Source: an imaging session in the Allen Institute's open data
# A visual cortex where most neurons answer a repeated picture late

A picture flashed at a mouse might be expected to set its visual cortex firing at once. In this trained mouse, only about one neuron in six peaked promptly, and then only briefly. Most neurons peaked as a repeated picture ended, or a third of a second later on a blank screen. While the animal sat still, each flash sent the whole column through two large swings, and leaving a picture out made the cortex more active than showing it. Running removed most of the second swing and most of that difference.

The neurons that did answer promptly were concentrated at depth and carried the clearest account of what was on the screen. News that the picture had changed was spread much more widely, including through cells that a repeated picture held down.

## The circuit and the experiment

Primary visual cortex receives the eye's signals through the thalamus. That input arrives mainly in layer 4, passes up to layers 2 and 3, and also reaches the large output neurons of layer 5. Local inhibitory cells limit the resulting activity, and running and arousal alter the balance.

This Allen Institute session followed 3,178 neurons in one seven-month-old female mouse. They lay in eight stacked planes, each 400 µm across, at depths of 56 to 307 µm, and each was sampled 10.7 times per second. The calcium indicator, jGCaMP8s, was expressed across neuron types and tethered to ribosomes to concentrate it in cell bodies. Most of the cells should be excitatory, but inhibitory cells are mixed in unlabelled.

The mouse was at a late stage of training in change detection. One of eight natural images appeared for 0.25 s, followed by 0.5 s of grey, over and over for an hour. Licking when the image changed earned water. There were 179 changes, and another 179 scheduled flashes were omitted. The mouse caught 67% of the scored changes, typically licking after about 0.45 s. It was also impulsive, cutting short three quarters of its trials by licking early and licking at 11 of 26 sham changes. It was still for 57% of the flashes and running for 31%.

"Activity" below means the rise in a cell's fluorescence from one frame to the next beyond what passive decay would leave, as a percentage of baseline fluorescence. It is a proxy for firing with an approximate zero, so differences mean more than ratios. All measurements come from this one session. Other studies are named where they are used.

## What a repeated image does to the column

### 1. Neurons peak at three moments, and the mix depends on depth

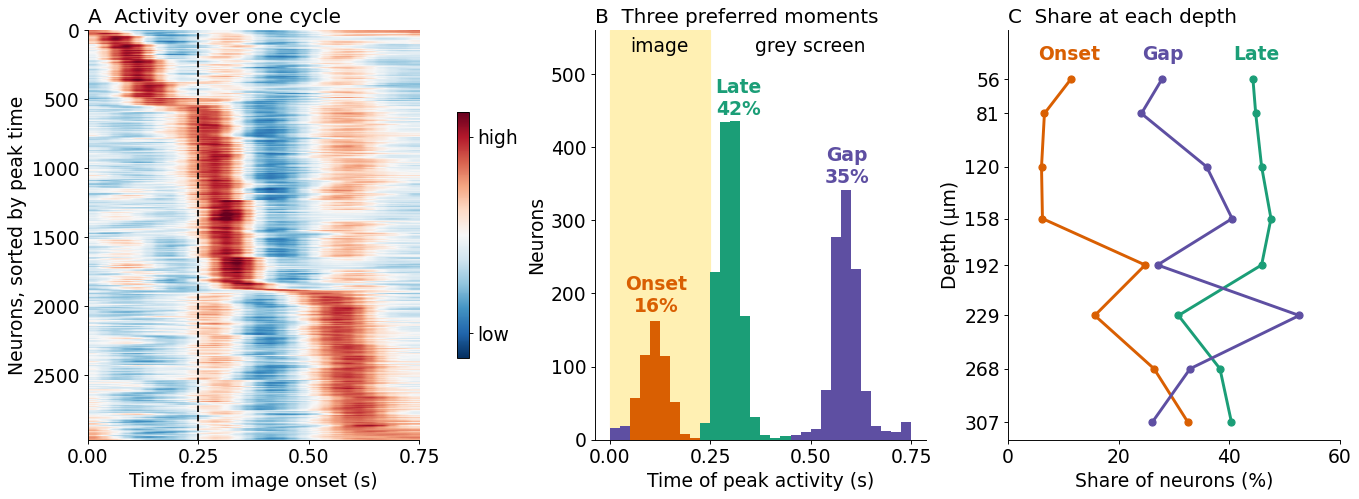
Nearly all neurons, 93%, followed the flash cycle reproducibly, against fewer than 1% when flash times were scrambled. Their peaks fell into three clusters. Onset cells, 16% of all neurons, peaked 0.11 s after the image appeared and had subsided by 0.2 s. Late cells, 42%, peaked at 0.29 s, just as it ended. Gap cells, 35%, peaked at 0.59 s, well into the grey. Panel A shows one half of the flashes, with cells ordered by their timing in the other half. Of the cells that followed the cycle, 86% fell in the same group in both halves.

Onset cells were scarce near the surface, making up only 6–7% of neurons between 81 and 158 µm. Their share jumped to 25% at 192 µm and reached 33% at 307 µm. Gap cells were commonest at 229 µm, where they made up 53%, twice their share in the plane just 37 µm above.

These groups describe tendencies and should not be taken for cell types. Running raised the onset share from 11% to 24% and cut the gap share from 47% to 22%. A different estimate of firing also moved the border between onset and late cells, giving 25% and 27%, though it left gap cells at 38%. By every estimate, onset cells were a minority.

The groups also average over the eight images. Compared with an omitted flash, any one repeated image promptly excited about 12% of neurons and suppressed 24%, but 37% were excited by at least one of the eight.

The probable explanation is that a well-known image strongly excites a few neurons, which recruit inhibition that holds back the rest. The remaining cells then fire when that inhibition lets go. Inhibition itself was not measured here.

### 2. The still cortex swings twice, and running damps the second swing

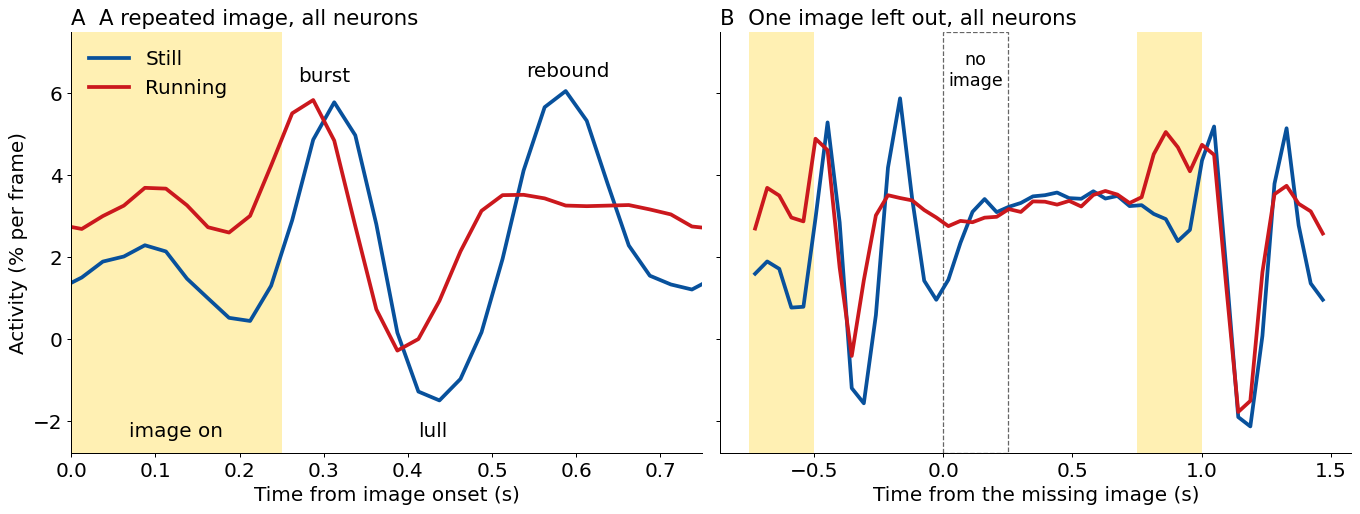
In the still mouse, average activity dipped at 0.2 s, burst at 0.31 s, fell into a deep lull at 0.43 s and rebounded at 0.59 s. The wave was nearly universal: 82% of neurons were significantly more active in the rebound than in the lull.

The first burst is unlikely to be simply a response to the image turning off. It peaked only 0.06 s after the image ended, whereas even onset cells needed 0.11 s to peak. The timing fits a different pattern. Each transition on the screen, on or off, was followed by a trough about 0.2 s later and a peak just over 0.3 s later.

Running preserved the burst, shortened the lull and removed most of the rebound. The rebound stood 4.9 points above its neighbouring troughs in the still mouse (95% interval 4.6–5.2), and 1.4 points in the running mouse (1.2–1.6). This difference held at every depth and in every quarter of the hour.

Movement of the brain is a poor explanation, since the wave was largest when the mouse neither ran nor licked. It was twice as large in cell bodies as in the tissue around them, which argues against background contamination. It also needed the image. When a flash was omitted, no third peak followed, and activity settled on a plateau.

The spacing of the two peaks corresponds to about 3.6 Hz, close to rhythms known from electrical recordings. Familiar stimuli evoke oscillations near 5 Hz in mouse visual cortex (Gao, Lim and Chubykin, 2021), and a 3–5 Hz rhythm has been tied to the loop between thalamus and cortex (Nestvogel and McCormick, 2022). Two peaks do not establish a rhythm, however, and their spacing may simply follow the 0.25 s length of the flash. My guess is that each transition briefly silences that loop, which then fires in rebound unless running keeps it steadily excited.

The wave did not evidently blind the animal. Its strength just before a change did not predict whether the mouse would catch that change, once image and running were matched.

### 3. A missing image releases neurons that the flashes hold down

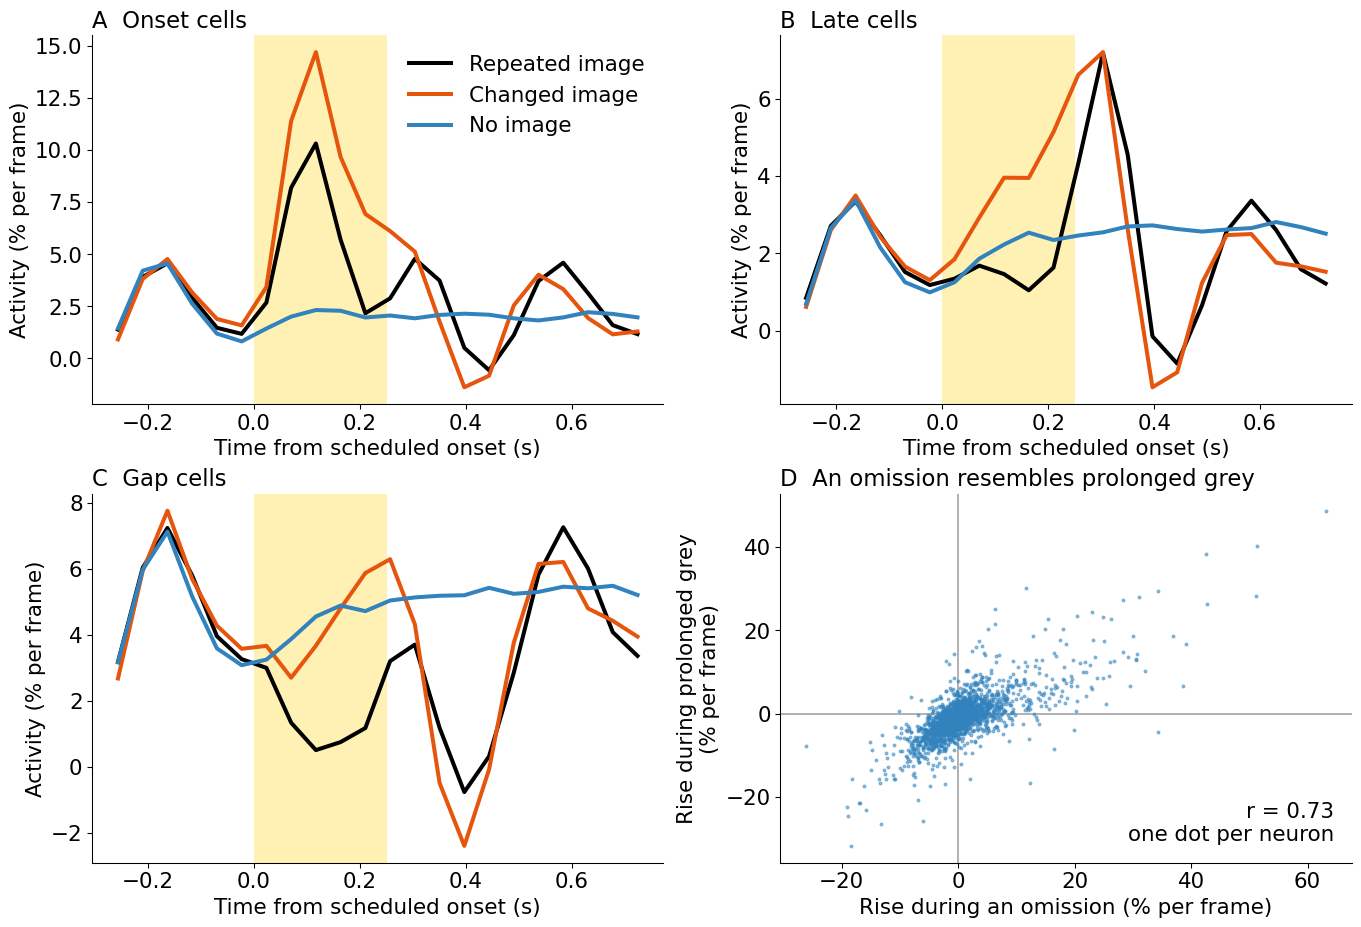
An omission significantly raised activity in 33% of neurons and lowered it in 19%, compared with the preceding cycle. Gap cells showed the effect most clearly (panel C). Their activity was 0.9 during a repeated image and 4.5 at the same moment when no image came.

The net effect depended on the animal's state. In the still mouse, activity averaged over all neurons was 2.0 across an ordinary cycle and 3.2 across an omitted one, although the rise was only 0.3 in the first ten minutes. In the running mouse the figures were 2.9 and 3.2. Fluorescence crept upward late in the hour, when the mouse ran most, which inflates both running figures. At matched times, running raised activity by about 0.4 in an ordinary cycle and lowered it by about 0.5 in an omitted one, closing the difference from both sides.

Extra activity during an omission could be a signal of violated expectation, but two observations favour a plainer reading. First, the population produced no peak at the moment the image was due. Activity in the still mouse climbed out of the last trough of the wave, and activity in the running mouse stayed nearly flat.

Second, much the same neurons were active on a grey screen when no flash could be expected. Across cells, the rise during omissions correlated with the rise during a minute of grey after the task had ended (r = 0.73, panel D). It also correlated with the rise during grey before the task began (r = 0.60).

The match is incomplete. In omission-activated cells, prolonged grey produced only about 40% of the rise that an omission did. The excess could be a passing rebound from suppression, or it could contain some expectation.

In other mice doing this task, VIP inhibitory neurons are suppressed by familiar images and ramp up during omissions (Garrett and colleagues, 2020). Here the activated cells made up 22–43% of every plane, far too many to be VIP cells alone, so many are probably excitatory. That agrees with spike recordings in which visual neurons ramp through an omission without marking the expected moment (Nitzan and Buzsáki, 2025).

## What the circuit keeps from one flash to the next

### 4. A changed image recruits cells that a repeated image leaves quiet

When the image changed, average activity during the flash rose from 2.0 to 5.0. A third of the neurons increased significantly, or 22% with all surrounding fluorescence subtracted, and only 1% decreased. Stronger responses to a change are standard in this task. The less obvious result is how widely the increase was shared.

Onset cells rose from 6.8 to 10.8, late cells from 1.4 to 3.9, and gap cells from 0.9 to 4.1. Late and gap cells together supplied three quarters of the added activity, in line with their numbers. On average, a changed image no longer suppressed the gap cells, whose activity stayed close to its blank-screen level.

That average hides selectivity. During changes, gap cells reached 11.1 for their best image and 1.2 for their worst, with the ranking taken from separate trials. Many cells that look merely suppressed thus have a preferred image. Repetition pulled the response to that image down to 3.9, about the blank-screen level.

One exposure did most of the work. By the second flash of a new image, average activity was back at 1.9, and further repeats did not lower it. Licking and reward may deepen that drop: activity fell to 1.1 after caught changes and to 3.5 after missed ones, where about two thirds of the increase had gone. Recovery was also quick. A single omission, which stretched the grey from 0.5 to 1.25 s, lifted the next response to 3.4, about halfway to a change response.

The identity of the previous image mattered little, provided it was different. Among 621 cells driven by at least two images, the response to the favourite was 8% smaller after the runner-up than after a poor image. The loss was similarly small across all selective cells.

The probable mechanism is adaptation in the particular inputs that each image uses. General fatigue of the cell would carry over between images much more than this. If excitatory synapses weaken after one use while inhibition persists, a repeat becomes suppressive and a different image still gets through.

### 5. The blank screen carries a fading trace of the last image

Activity in the final quarter-second of grey identified the preceding image on 93% of held-out flashes, where chance is 12.5%. Lingering calcium is the obvious rival explanation. Yet accuracy was still 81% after discounting what each cell's own earlier fluorescence predicted. The cells' image preferences in the gap also resembled their preferences during the flash only weakly (r = 0.28).

Omissions showed the trace fading. Accuracy fell to 80%, 63% and 45% over the three successive quarter-seconds of the omitted cycle. Discounting earlier fluorescence, which also removes any real sustained firing, left 21% in the last of these. That barely exceeds the 19% that shuffled labels could reach.

The cortex therefore still holds information about the old image when the next one arrives, and loses much of it over roughly a second. This need not be an actively maintained memory. A retinal afterimage, or uneven recovery from adaptation, would leave the same kind of trace.

## From cortex to choice

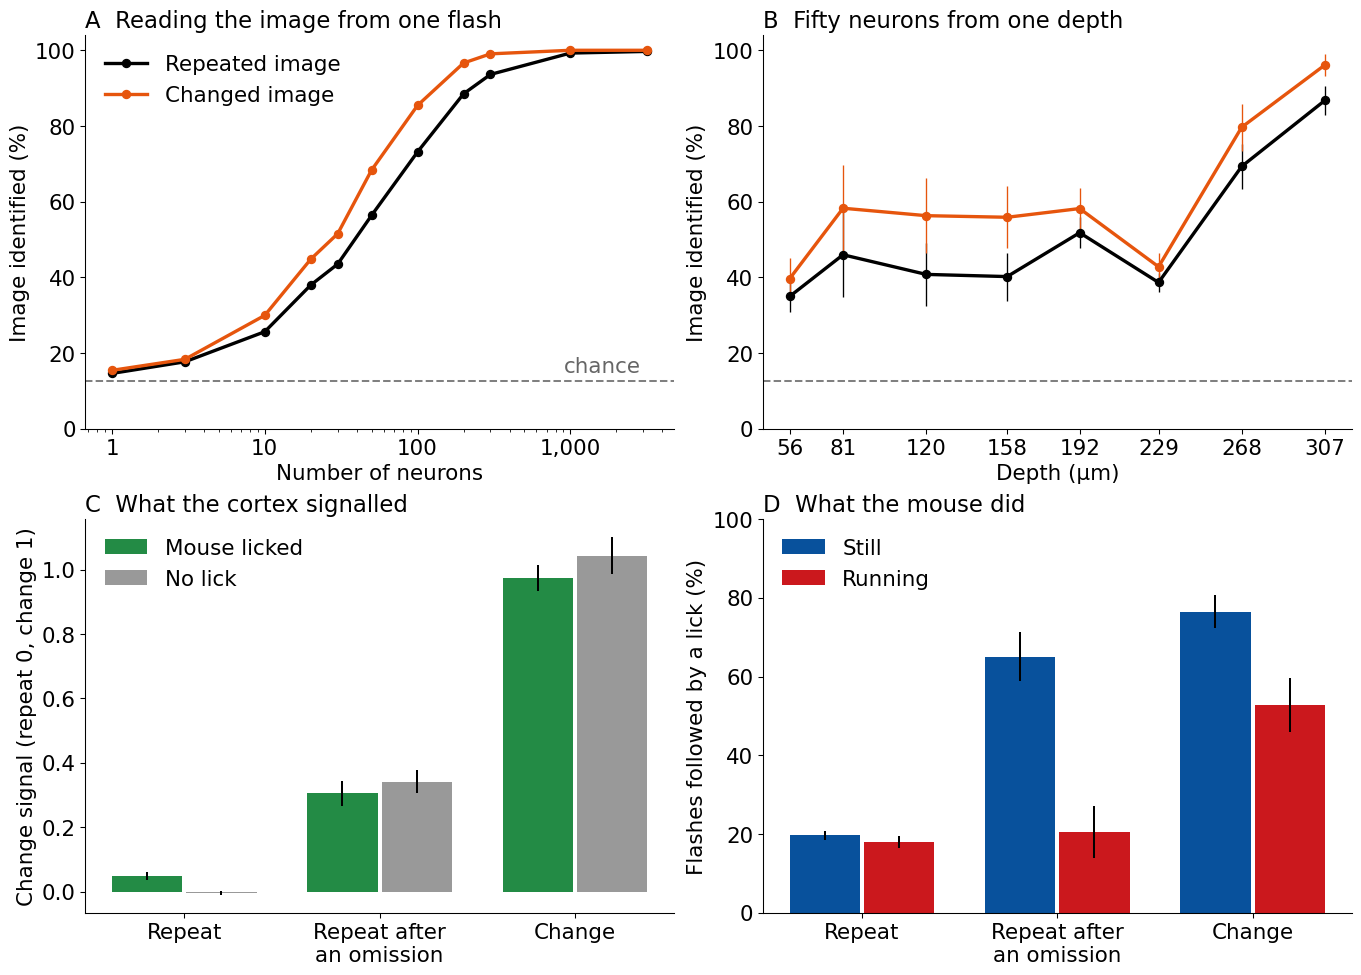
### 6. The deepest neurons identify the image best, and preferences hold for the hour

A linear readout of 50 randomly chosen neurons identified a repeated image from a single flash 56% of the time, and a changed image 68% of the time. With 200 neurons, accuracy reached 89% and 97%. With all of them it exceeded 99%. Behavioural state was also widely available: 100 neurons told running from stillness with 88% accuracy.

Which neurons were sampled mattered greatly. During the flash, fifty onset cells identified a repeated image 89% of the time, against 42% for fifty late cells or fifty gap cells, which did no better at their own peaks. Fifty neurons from 307 µm scored 87%, while fifty from any plane down to 229 µm scored 35–52% (panel B, where bars show the spread across samples). Responses distinguished the images significantly in 91% of neurons at 307 µm and in 33% at 81 µm. Better signal quality does not explain this, because groups matched for cell size and noise still scored 83% against 36–47%.

Cell bodies in the two deepest planes were large, with cross-sections of 120–130 µm² against about 90 µm² in the four planes above. They look like layer 5 neurons beneath a densely packed layer 4, although the nominal depths are shallow for that and the assignment is a guess. Denser, more dependable firing in deep neurons would explain their advantage over the sparsely responding upper layers.

Preferences did not measurably drift. Among 1,027 cells that were selective in the middle of the task, image preferences in the first and last 20 minutes had a median correlation of 0.87. Two samples interleaved in time gave 0.88. The favourite image stayed the same in 69% of cells, against 71% for the interleaved samples. A readout built on the first 20 minutes was 99.6% correct in the last 20.

### 7. The cortex registers the changes that the mouse misses

Population activity in the first 0.23 s, before the usual time of licking, separated changes from repeats almost perfectly. It ranked a change above a repeat in 98% of comparisons, and 100 neurons managed 84%. On a scale where a repeat is 0 and a change is 1, this change signal averaged 0.97 when the mouse licked and 1.04 when it missed (panel C, with standard errors).

Misses were therefore not failures of this patch of cortex to register the change. Hit rates ranged from 20% to 89% across images, and the image most often missed evoked the largest average response. The full population predicted hits no better than knowing the image and the running speed. The one link to choice was small: repeats that drew a false lick scored 0.05, against zero for the others.

Omissions exposed a systematic mistake. When not already licking, the mouse licked at 19% of ordinary repeats and at only 9% of omissions. But it licked at 48% of the flashes that followed an omission, although these were never changes and never paid. Time since the last lick did not account for this. The cortex gave those flashes a change signal of about 0.3, as expected if adaptation had partly worn off. A model based on depressing synapses makes the same error, as do other mice (Hu and colleagues, 2021).

Here the error depended sharply on state (panel D), even allowing for time in the session. The still mouse licked at 39 of 60 flashes after an omission, or 65%. The running mouse licked at 8 of 39, or 21%, about its rate for any repeat. It also caught fewer real changes, 53% against 77%. Yet the cortical signal after an omission was no weaker during running, 0.37 against 0.27, and it did not distinguish the flashes that drew a lick.

Adaptation can thus explain why such a flash is tempting, but not when the mouse gives in. My guess is that a later stage demands more evidence while the animal runs, so that a partial change signal passes only during stillness.

## How far this goes

This session suggests a circuit with two jobs divided unevenly. A minority of promptly responding neurons, commonest at depth, reports the image stably through repetition. A much larger population stays mostly quiet as a repeated image appears, fires in the later burst and rebound, and joins in when the image changes.

One session cannot show that training created this arrangement, since there were no unfamiliar images for comparison. Pupil size was unavailable, so running stands in for a broader change in arousal. The flash never varied in length. Varying it would be the most direct test of whether the late and gap peaks belong to the stimulus or to a rhythm of the circuit's own.

